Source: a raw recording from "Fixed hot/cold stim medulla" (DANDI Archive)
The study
The authors image live larval zebrafish by two-photon microscopy while the water flowing past is warmed and cooled, to ask how medulla neurons represent hot and cold.

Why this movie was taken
It is one of many optical planes through the hindbrain, recorded one after another, each during its own run of the same temperature sequence. Nobody chose it for its content; it may be uneventful. The larva is 5 days old, nac -/-, Elavl3-H2B:GCaMP6s: the indicator sits in neuronal nuclei, so each small spot is a nucleus, brighter when its neuron is active. One grey panel, aimed at the medulla; neighbouring regions may be included. 171 frames, each a 6.3 s average, 0-1068 s; 0.893 µm per pixel (field about 400 µm). Approximate water temperature: 24.6 °C to 33 s; 19.1 by 80; 24.8 at 108-141; 30.2 at 167; 28.4 at 197; 32.8 at 226; near 31.8 to 311; 19.1 by 418; near 18.6 to 501; near 24.9 at 544-629; near 31.5 at 664-737; 25.6 at 809; 24.3 at 871; near 18.5 at 930-973; 28 at 1012-1024; 25.3 at 1053; 28 at 1068. Smoothed, fixed contrast, no motion or bleaching correction; averaging hides fast events, fine speckle is noise, focus can drift, and the view may be rotated or mirrored.

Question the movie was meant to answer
Does nuclear fluorescence in this plane change with water temperature, and if so where, when and in which direction?

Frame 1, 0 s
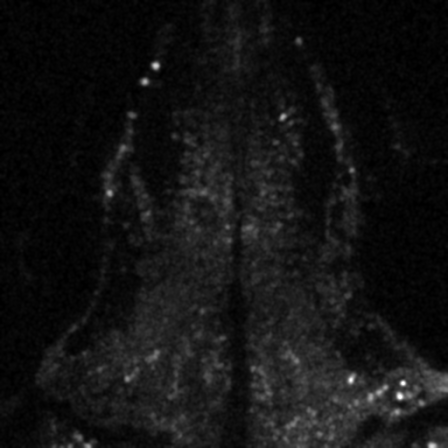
The larva's hindbrain converts water temperature into changes in swimming. In other larval zebrafish work, sensory neurons of the trigeminal ganglion detect heat and pass the signal to hindbrain neurons, some following temperature itself and others its rise or fall. Those circuits then bias motor neurons and reticulospinal cells. How the medulla represents cold as well as heat is what the cooling and warming sequence will probe. Firing admits calcium, which reaches the nucleus and brightens H2B:GCaMP6s slowly, over seconds, so sustained responses should show best.

Here the two halves of the hindbrain flank a dark, cell-poor midline. The tissue tapers toward one end, probably caudal medulla and spinal cord, and widens toward the other, probably rostral hindbrain near the cerebellum. The thin lateral outlines are probably skin or other tissue around the brain.

At about 24.6 °C, before the first cooling, most nuclei are dim, consistent with low baseline calcium. A few stand out, including one in the caudal medulla and a cluster at one rostrolateral edge. A single frame cannot separate tonic firing from strong indicator expression or autofluorescence; only changes that follow temperature can. The left-right difference in the rostral tissue may simply reflect a tilted plane.

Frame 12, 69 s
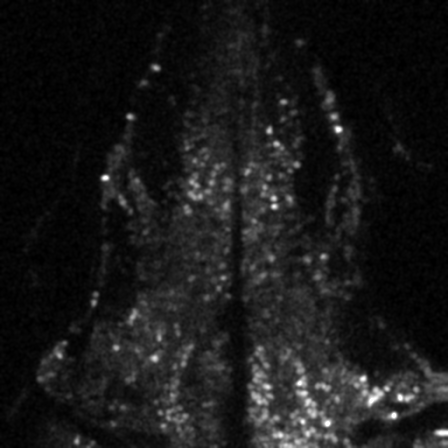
Many hindbrain neurons probably fire more as the water cools, admitting calcium that reaches their nuclei. From 38 to 69 s, as the water falls from about 24 °C toward 20 °C, nuclei in two longitudinal columns of the rostral hindbrain brighten progressively while keeping their positions. Scattered medullary nuclei also brighten on both sides, and a small lateral group between these regions stands out only by 69 s. In other larval zebrafish work, hindbrain stripes group neurons of similar transmitter type and age, so the columns may be related cells sharing input.

Not all of the change is thermal. Nuclei sharpened and shifted during the first 25 s, at steady temperature, and one very bright rostrolateral nucleus vanished, so the plane probably moved. The stronger rostral signal on one side still fits a tilted plane. Cooling alters GCaMP itself, but the unevenness favours selective activity. Cooling rate, absolute cold and further drift remain inseparable until the water rewarms.

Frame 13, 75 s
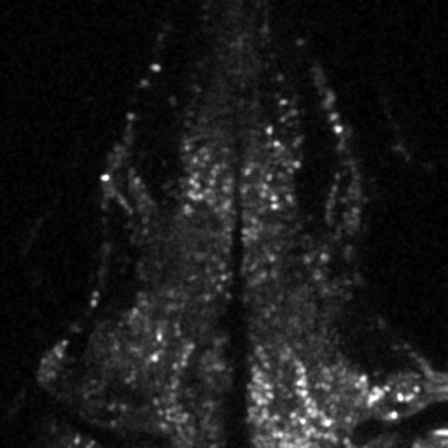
The hindbrain neurons that brightened during cooling are probably still gaining a little nuclear calcium as the water nears its low of about 19 °C. From 69 to 75 s the rostral longitudinal columns, the scattered medullary nuclei and the small lateral group keep their places, and nuclei across the field brighten by about 6%. This fits continued firing in the cold, but nuclear calcium and GCaMP6s decay over seconds, so a response to the cooling itself would look similar across one frame.

The clearest local gain is beside the medullary midline, where paired groups rise by roughly a fifth to a quarter and resolve into separate nuclei. These neurons may be starting to join the cold response, or may be coming into focus. In the rostral hindbrain on the dimmer side the few differences are mixed: one nucleus fades almost to background and a lateral neighbour dims, while another nearby brightens slightly. Such opposite changes among neighbours probably reflect a slight focus shift or ordinary activity fluctuations more than a shared thermal response.

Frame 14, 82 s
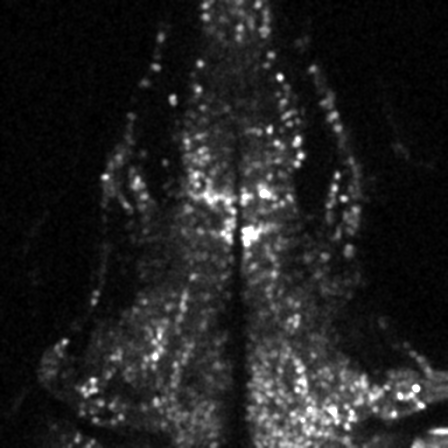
The hindbrain probably shifts through the optical plane here, bringing a different set of neurons into view as the water reaches its low and starts to turn. Within one frame, clusters on both sides of the medullary midline become very bright, with a transverse band just caudal to them. Nuclei at the caudal end, along the lateral medulla and in a rostrolateral group on the dimmer side also stand out. In the same frame an isolated body lying outside the brain, between the medulla and the outer outline, brightens more than fourfold, and chains of cells flanking the medulla appear with it. A dark-centred ring of nuclei appears in the medulla, and the medial rostral column on the brighter side loses its contrast. The outer outlines keep their place, but some of their spots change, so the movement is mainly in depth.

A shared rise in calcium may add to this, perhaps around a swim or struggle prompted by the cold; paired recruitment would fit premotor or reticulospinal drive, though cell type and tail movement are not shown. The change is more abrupt than the gradual cooling response, so temperature alone explains it poorly. Decay of the midline clusters over the next frames would favour a calcium transient.

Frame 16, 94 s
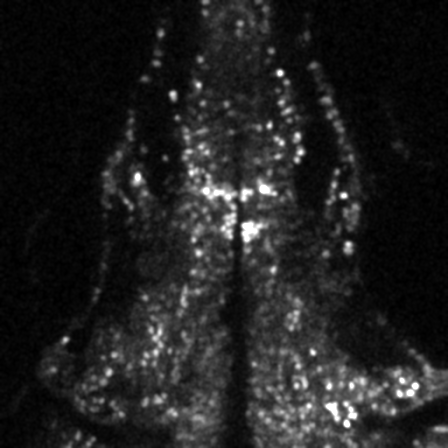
Many rostral hindbrain neurons probably lose nuclear calcium as the water rewarms from its low near 19 °C. On the brighter side, the densely packed nuclei near the midline dim step by step from 82 to 94 s, and the medial column fades on the other side. This fits neurons driven by cooling or cold falling quiet. Neighbours do the opposite: a compact rostrolateral cluster stays bright or brightens, an isolated nucleus nearby rises, and a lateral medullary nucleus strengthens. These could be warming-responsive cells, but one ramp cannot establish that.

The paired midline clusters and transverse band barely decay over 12 s, so my earlier idea of a brief swim-related burst now looks weaker; sustained firing or nuclei that came into focus fit better, although display saturation could hide some decline. The whole brain also slides a few micrometres caudally, and a row of medullary nuclei appears on one side, so continuing plane drift may explain part of the rostral dimming too.

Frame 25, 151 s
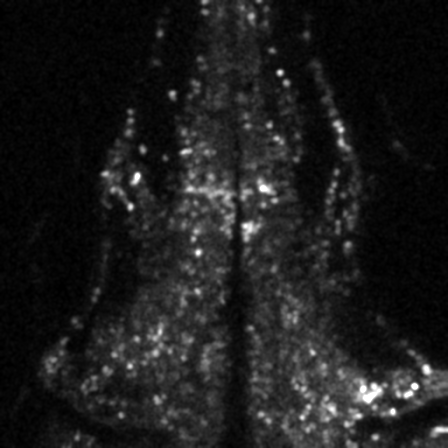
The paired midline medullary neurons keep high nuclear calcium through the hold near 24.8 °C, or else simply remain in focus. Apart from a partial dip at 113 s, they stay bright to 138 s, then weaken by 151 s as the water heats, with the transverse band fading most on one side. They were dim at nearly this temperature before cooling, so temperature alone cannot set their brightness. Recent thermal history could, but so could a changed plane.

The new fading may be heat suppressing these cells. However, rostral nuclei dim too, and heating itself can lower GCaMP fluorescence.

Between 113 and 126 s the mosaic changes at steady temperature: part of a lateral medullary row fades, and other nuclei sharpen beside the rostral midline. In the rostrolateral tissue, one bright cluster fades while another, farther lateral, emerges before heating resumes and persists. That weakens my earlier idea of warming-responsive cells there; drift into neighbouring cells is more likely, although changing activity remains possible.

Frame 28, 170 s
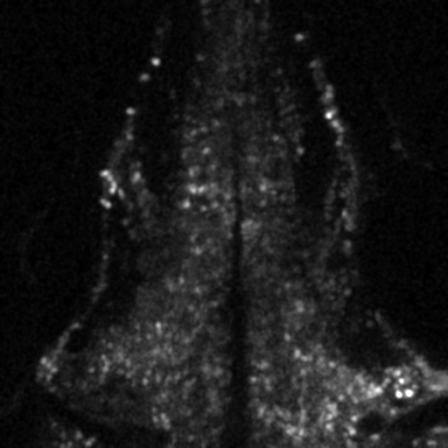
The paired midline medullary neurons are probably leaving the optical section rather than being silenced by heat. They dim slightly by 157 s, then at 163 s, well into the climb toward 30 °C, they brighten on both sides and resolve into separate nuclei. By 170 s they have sunk almost to background. That rebound weakens my earlier suggestion that heat suppresses them, though a brief burst of firing during warming remains possible.

The loss at 170 s is wide and abrupt. Nuclei of the caudal medulla, the transverse band and the lateral rows fade together within one frame, fast for nuclear GCaMP6s. Meanwhile, different nuclei appear along the lateral edges, and a rostrolateral cluster resolves into a ring as its medial neighbour changes. A global effect of heat on the indicator would dim cells without exchanging them, so tissue movement through the plane fits better. The warming may have triggered a struggle, but no tail movement is shown. No clear heat-activated group can be identified here.

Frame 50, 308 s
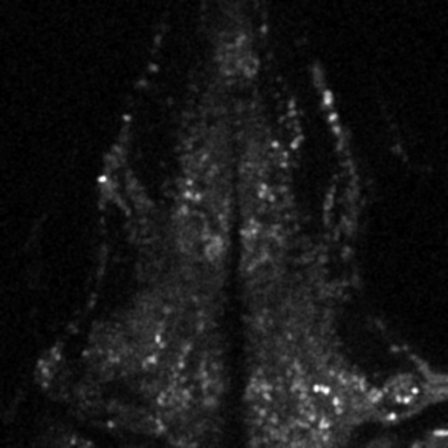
The hindbrain shows no broad activation by sustained heat; its neurons mainly pass in and out of the plane as the water reaches and holds near 32 °C. On the brighter side, a small row of rostral nuclei is bright at 195 s, during the brief cooling to about 28 °C, loses about two fifths of its signal by 214 s as the water heats again, and recovers through 239 s to its brightest at 264 s. It then varies only modestly to 308 s. During the loss the brain slides about 2 µm caudally and back, and neighbouring nuclei are exchanged, so displacement explains the dip better than a pause in firing. The row then stays bright through constant warmth, which fits tonic activity or strong indicator expression.

A caudal medullary cluster and a lateral medullary column appear by 195 s and mostly persist, but single frames near 251 s and 276-283 s still exchange cells, so the plane has not fully settled. Patches flanking the medullary midline strengthen unevenly by 264 s and again at 308 s. They could be slow heat-responsive neurons, but only their behaviour on cooling can test that. Rostral tissue on the dimmer side ends slightly fainter, from reduced firing, heat acting on GCaMP, or drift.

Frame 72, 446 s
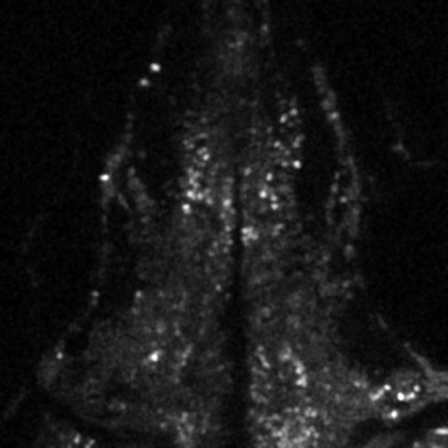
Cooling again probably drives neurons in the rostral columns and medulla. As the water falls from about 32 °C, two longitudinal columns on the brighter rostral side begin to emerge by 352 s, strengthen to 402-421 s and remain visible at 446 s. Medullary nuclei on both sides become brighter and more distinct by 402-446 s. Columns in the same region also appeared during the first cooling, so this recurrence strengthens the case for cold or cooling responses. In the cold hold, the medial column weakens more than the lateral one, perhaps because its cells favour falling temperature over cold itself.

Drift still limits this. Between 352 and 377 s, a bright rostrolateral pair disappears, spots in the outer outline change and the caudal medullary cluster fades, so the plane probably shifted during the ramp. My suggestion that the patches flanking the medullary midline respond slowly to heat now looks weak: one fades, but its partner stays bright in the cold.

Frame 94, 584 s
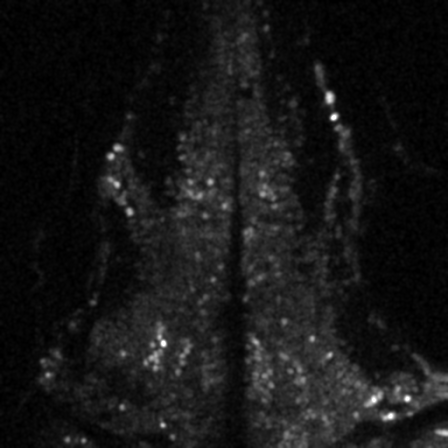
Medullary neurons probably hold raised nuclear calcium through the cold and lose some of it on rewarming. Nuclei on both sides of the medulla keep the same places and brightness from 446 to 490 s, near 18.6 °C, in one of the stablest stretches of the recording, favouring a sustained cold signal over a response only to falling temperature. In the same stretch the medial rostral column keeps fading while the lateral column holds. That supports my suggestion that the medial column prefers falling temperature, or adapts to cold, since the water is steady and most nuclei stay in place.

Medullary nuclei dim by 515 s as the water warms, and fall by about 15% overall by 540 s. The lateral rostral column weakens at 515 s and breaks up by 540 s. The 515 s dimming comes while several landmarks remain, so lower activity probably contributes. By 540 s the spots in the outer outline have exchanged and the medullary texture differs, so drift explains part of the later loss.

Beside the rostral midline, nuclei emerge on both sides, strongest at 540-559 s and weaker by 584 s. They are a different set from the cold-phase column, and could respond transiently to warming or be newly in focus. The lateral cluster that brightens on the dimmer side at 559 s does so at steady temperature.

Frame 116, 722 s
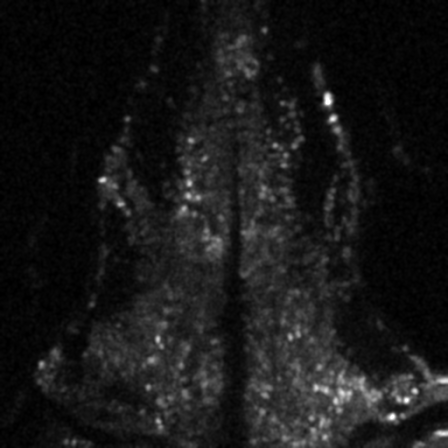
Some medullary and rostrolateral neurons may build up nuclear calcium during sustained heat, but the brain is also settling into a different plane. Once the water is near 31.5 °C, a patch beside the medullary midline on one side, a caudal medullary cluster, a lateral medullary row and a rostrolateral group on the opposite side from the patch all strengthen from 678 to 722 s, with medullary nuclei rising by about a third. Heating usually lowers GCaMP fluorescence, which makes the gain notable. However, many nuclei and outline spots are still exchanging, chiefly up to about 700 s, and the outline as a whole does not brighten.

The mosaic at 722 s closely matches that near the end of the first warm period, where a caudal cluster, lateral column and midline patches also appeared. Heat therefore seems to bring nearly the same plane back into view, through tissue displacement or movement, and recurrence alone does not prove activity. A slow heat response in these cells remains possible.

The rostral midline nuclei I thought might respond to warming change oppositely on the two sides by 628 s at steady temperature and are not clearly re-recruited by heating, which weakens that idea.

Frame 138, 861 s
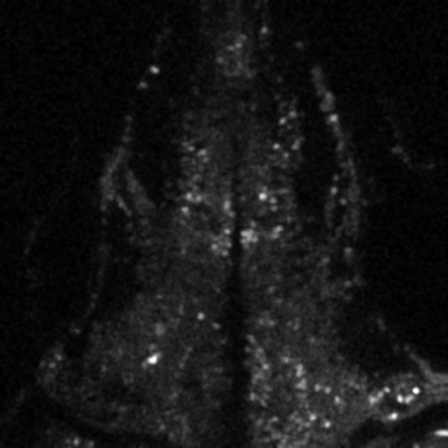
The hindbrain probably returns toward the plane it occupied during the earlier long cooling, so two longitudinal columns on the brighter rostral side come back into view as the water drops from about 31.5 °C toward 24.5 °C. They are distinct by 792 s, and their pattern nearly repeats that seen at 364 s, in the same phase of the earlier descent. The columns barely gain brightness, and rostral nuclei then dim slightly to 861 s, so this episode gives little evidence that falling temperature alone drives them. A short row of rostrolateral nuclei behaves differently: it flares modestly in place at 748-754 s, early in the descent, then dims gradually. Outline spots still hold there, so a brief calcium response is plausible, although ordinary fluctuation is too.

Paired clusters flanking the medullary midline build from 766 s, are clear by 792 s and remain so. The patch I read as heat-responsive does not fade with the heat, so that interpretation now looks weak. The caudal cluster does fade, as a heat response should, but between 766 and 817 s the outline spots exchange and the dimmer rostral half loses its texture, again pointing to a changing plane.

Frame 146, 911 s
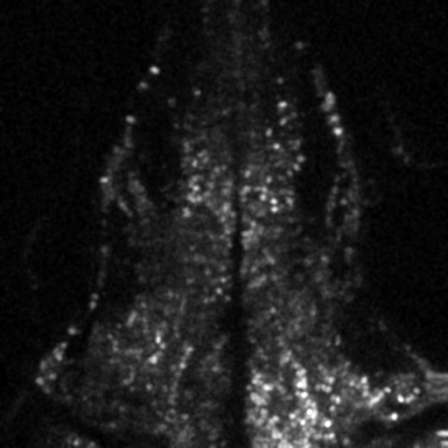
Cooling below the 24 °C hold probably drives many rostral and medullary neurons to fire more, raising their nuclear calcium. On the brighter rostral side, nuclei stay fairly steady to 880 s, brighten modestly by 886-892 s as the water falls, then climb faster at 905-911 s. The lateral column keeps its position throughout, so the same neurons probably intensify there as others join around them. Medullary nuclei on both sides also strengthen, though less.

The columns' pattern closely repeats the one seen late in the first cooling, so some of the same neurons probably respond to both. Columns that strengthen so much nearer 20 °C fit a signal related to cold level, perhaps combined with cooling rate.

The gain is uneven: the paired midline clusters hardly change and the caudal medullary cluster disappears, so cooler-water enhancement of GCaMP cannot explain everything. However, new spots in the outer outline and new nuclei in the dimmer rostral half show that the plane also shifts, particularly by 905-911 s, and may contribute to both gains and losses.

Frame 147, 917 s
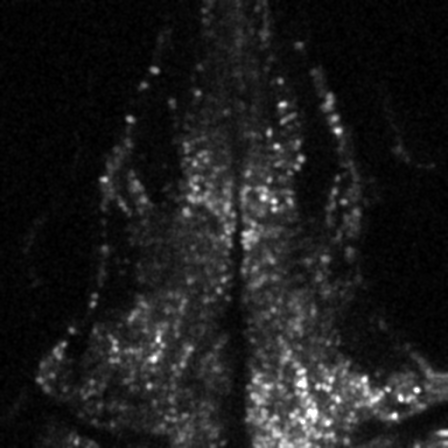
The rostral neurons on the brighter side have nearly stopped gaining nuclear calcium, even though the water is still cooling toward about 18.5 °C. Their medial column keeps its brightness from 911 to 917 s and the lateral one gains only a little, so the surge has slowed. This fits a signal near its plateau, but display saturation could hide a further rise in the brightest cells.

Compact groups on both sides of the medullary midline brighten, and other medullary nuclei rise by about a tenth. In the dimmer rostral half, nuclei that were already visible hold position and brighten slightly, and a small lateral group becomes brighter. These neurons may be joining the cold response; the midline pair showed a similar small gain late in the first cooling.

Most outline spots stay fixed, so a large plane shift is unlikely. However, a few neighbouring nuclei change shape or exchange, leaving small focus changes as an alternative.

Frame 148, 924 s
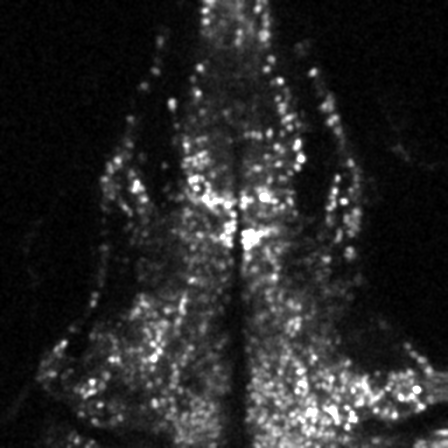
Neurons flanking the medullary midline become intensely bright as the water nears 18.5 °C, probably because the brain shifts in depth through the plane while cold-linked activity is also high. Within one frame, paired clusters already visible at 917 s flare in place, and a transverse band crosses both sides. Nuclei at the caudal end, along both medullary edges and in lateral groups beside the medulla brighten too. The isolated body outside the brain that appeared with them at 82 s nearly triples in the same frame, several outline spots fade while others appear, and the medullary nuclei sharpen.

The pattern resembles that of 82 s, also near a cold low. On that occasion it lasted well into water at 24.8 °C, so it does not need cold to stay bright, and cold may simply bring this plane back into focus. A struggle could produce both displacement and recruitment of premotor cells; tail movement is not shown.

The medial rostral column on the brighter side loses contrast against newly bright neighbours, as it did at 82 s, while the lateral column gains about a fifth. The plateau I inferred at 917 s is therefore uncertain.

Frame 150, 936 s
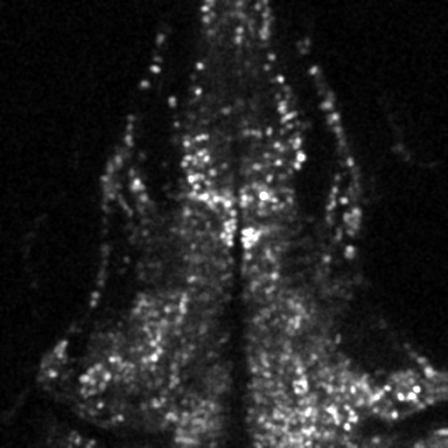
Hindbrain neurons probably begin to lose nuclear calcium after the abrupt 924 s change, although the water stays near 18.5 °C. The paired midline medullary clusters and transverse band dim only slightly by 930 s and more by 936 s, when crowded cells resolve into separate nuclei. Lateral medullary groups and much of the brighter rostral half fade with them, by about a tenth. A gradual fall over 12 s is compatible with nuclear GCaMP6s decaying after shared activity, and the steady cold means that temperature alone does not set these levels. The midline clusters remain bright, so some firing may continue.

The brain holds its lateral position to within a fraction of a micrometre, but a slow change of depth probably contributes. The isolated body outside the brain dims alongside the medullary groups, and some spots in the outer outline brighten. In the dimmer rostral half, a rostrolateral group resolves into a brighter ring while its neighbours dim, which suggests different nuclei entering focus more than selective activation.

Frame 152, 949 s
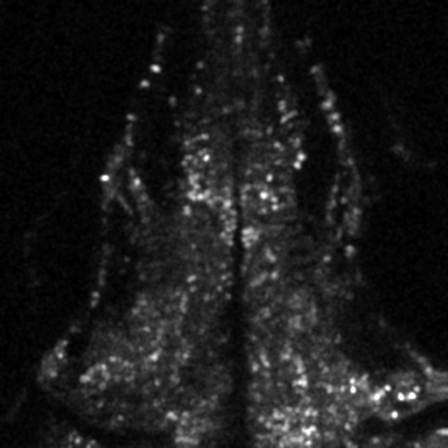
Medullary neurons across both sides lose brightness together while the water stays near 18.5 °C, probably because the tissue shifts slightly in depth, with falling nuclear calcium as a further contribution. Most of the loss comes by 942 s, about a third in the paired midline clusters and half at the caudal end, then levels off by 949 s. The clusters dim in place with their individual nuclei still recognisable, which a decaying calcium signal would also produce. However, the isolated body outside the brain loses more than half its signal in the same step, one outline spot brightens sharply at 942 s, and small nuclei beside the midline become distinct by 949 s.

The loss is uneven: nuclei of the rostral hindbrain fade less than the medullary groups, and a few far-lateral rostral nuclei on the brighter side stay bright. That suits a tilted section leaving some cells as it enters others, though different rates of decay could do the same. This dimming without warming therefore says little about whether the medulla carries a sustained cold signal.

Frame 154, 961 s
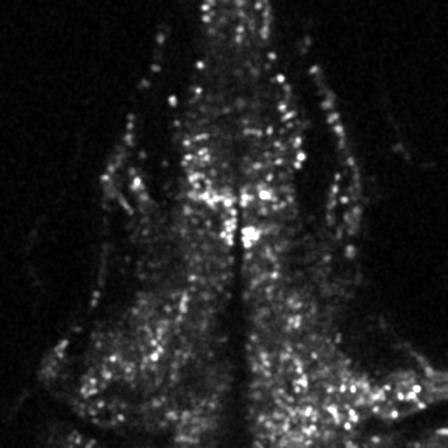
Neurons flanking the medullary midline regain their brightness while the water stays near 18.5 °C, probably because the plane returns to their centres, though a second shared rise in nuclear calcium remains possible. The paired clusters and transverse band brighten in place by 955 s, and by 961 s the caudal nuclei and a string along each medullary edge are also bright. This closely repeats the 924 s pattern, so temperature change cannot be the immediate trigger. Repeated struggles recruiting premotor cells remain a guess.

Tissue movement is the better explanation. The isolated body outside the brain recovers in step with the clusters, the outline spot that brightened at 942 s fades as they return, and two others fade with it. The medullary ring seen after the first cold low also reappears, and separate nuclei replace a rostrolateral cluster on the dimmer side.

The recovery is incomplete: nuclei across the field remain about a seventh dimmer than at 930 s, while the isolated body exceeds its earlier level. Part of the decline after 930 s may therefore be a real fall in calcium during steady cold.

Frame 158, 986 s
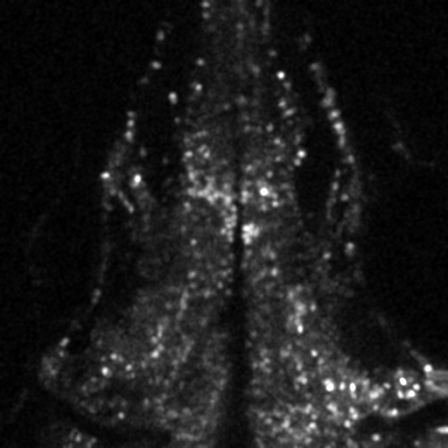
Neurons flanking the medullary midline hold their brightness for about 19 s, then dim by roughly a fifth early in rewarming, either because cold-driven firing falls or because the tissue moves. The paired clusters and transverse band change little from 961 to 980 s, so a single brief burst fits this episode poorly; sustained firing or a stable plane fits better. By 986 s, with the water probably one or two degrees above its low, they lose brightness in place. Caudal nuclei, the strings along both medullary edges and the rostral columns on the dimmer side fade too.

That timing suits a loss of cold drive. However, the brain slides a little over 1 µm caudally in the same step, and an outline spot brightens as the clusters dim, as at 942 s. On the brighter rostral side, different nuclei appear along a lateral column and a rostrolateral group resolves into a ring. Movement therefore explains much of the change, and these newly bright nuclei are not clear warming responders.

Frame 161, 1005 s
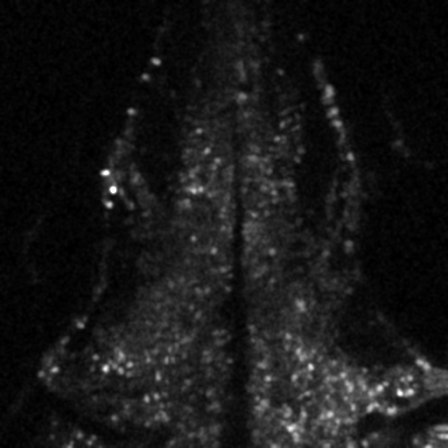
Medullary neurons flanking the midline lose their bright nuclear signal during rewarming, probably mainly because the tissue moves through the optical plane, although falling cold drive may add to it. The paired clusters and transverse band hold at 993 s while the water is already warming, then blur and dim together at 999 s, and are almost gone by 1005 s, when the water is probably near 26 °C. Caudal nuclei and the rostral columns go with them. This stepwise loss, repeating the 170 s episode, fits displacement better than a signal graded with temperature. The blurring supports that, and by 1005 s different, sharply focused nuclei occupy the medulla and outline spots have exchanged.

Just lateral to the medulla, a few cells appear by 993 s, while the midline cells hold, and stay bright. They could respond to warming, but a neighbouring bright cell fades, so a local focus change is equally possible. The rostrolateral ring persists but dims, giving no sign of recruitment by warming.

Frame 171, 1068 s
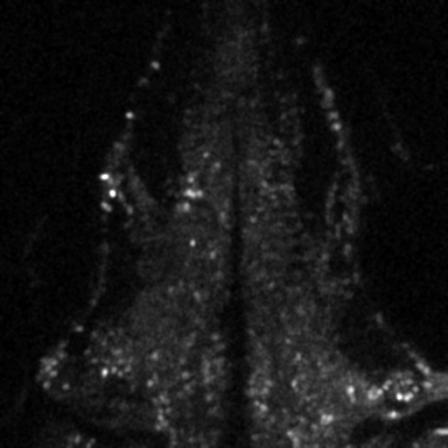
Temperature changes probably move this hindbrain reversibly through the optical plane, so its neurons can seem to switch with the water without changing their firing. As the water cools from 28 °C toward 25 °C, by 1037 s a single bright nucleus replaces the rostrolateral ring, bright cells lateral to the medulla exchange, and a column emerges in the dimmer rostral half. This arrangement lasts to 1055 s and closely resembles that of the earlier hold near 24.9 °C; by 1068 s, back near 28 °C, the ring and lateral cells return. The final mosaic matches both that of 1024 s and the earlier warming through about 29 °C, so tissue position follows thermal history repeatably.

The recurrence of the rostral columns alone is therefore weak evidence of firing. Their progressive brightening while most nuclei stayed in place, during the first and last coolings, is better evidence.

With the plane restored, most medullary nuclei at 1068 s are as bright as at 1024 s; only a few medial ones fade, which suggests ordinary fluctuation. One compact medullary group stays bright throughout. Cold-linked activity remains plausible, but this plane does not prove it, and it shows no clear heat response.

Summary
Temperature signals in larval zebrafish pass from sensory neurons to hindbrain circuits that bias swimming, according to other work. Here nuclear calcium reports sustained firing, but only while the same nuclei stay in the plane. Rostral columns brightened by about half, and medullary nuclei by about a quarter, during the first cooling (38-75 s), mostly in place. At 82 s the plane shifted: paired groups flanking the medullary midline and a transverse band appeared, lasted through rewarming to 138 s and vanished by 170 s. No broad heat activation followed. During the second cold hold (446-490 s) medullary nuclei stayed bright and the lateral rostral column held, while the medial column faded. A caudal medullary cluster and lateral row strengthened in heat (678-722 s), with cells still exchanging. Cooling by 792 s brought columns back into view with little gain, but from 880 to 917 s they brightened strongly in place. The midline groups flared at 924 s, dimmed by 949 s, recovered by 961 s and were almost gone by 1005 s, along with an isolated body outside the brain, so tissue movement dominated these steps.

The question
Partly. Fluorescence does change with water temperature. The most credible neuronal change is in the rostral columns, which brighten progressively during cooling (38-75 and 880-917 s); the medial one declines during steady cold (421-490 s). Medullary nuclei rise less and stay up in the cold. The outer outline also brightens by about 20-30% in those two coolings, so cooler-water effects on the signal or slow focus change may contribute, but the columns gain two to three times more. Other planes of this larva also brighten on cooling, and one shows medullary midline cells rising on each approach to the cold low and falling back during the hold or on rewarming. In this plane, the midline groups' abrupt changes (82, 170, 924-961, 1005 s) are mostly displacement: they stay bright at 24.8 °C to 138 s, and swing in steady cold. A heat response is only suggested.

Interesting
1. The medial rostral column fades in steady cold while the lateral column and medulla hold (446-490 s). It may signal falling temperature or adapt to cold, with its neighbours nearer to cold level. Low to moderate confidence; cooling at different rates to the same temperature, with a calcium-insensitive nuclear marker, would test it.

2. The cell mosaic returns with thermal history: the arrangement at 1037-1055 s resembles the 24.9 °C hold, and that at 1068 s resembles 1024 and 653 s. Tissue or its mount may expand reversibly, or muscle tone may change. High confidence in displacement, low in its cause. Repeating the sequence in paralysed larvae, and with beads in the agarose, would separate these.

3. The midline groups and transverse band appear together at 82, 924 and 961 s. They could be commissural or premotor neurons that are also cold-driven, but this plane enters and leaves them. Confidence in the recurrence is high; in activity, low. Fast volumetric imaging with tail recording would test it.

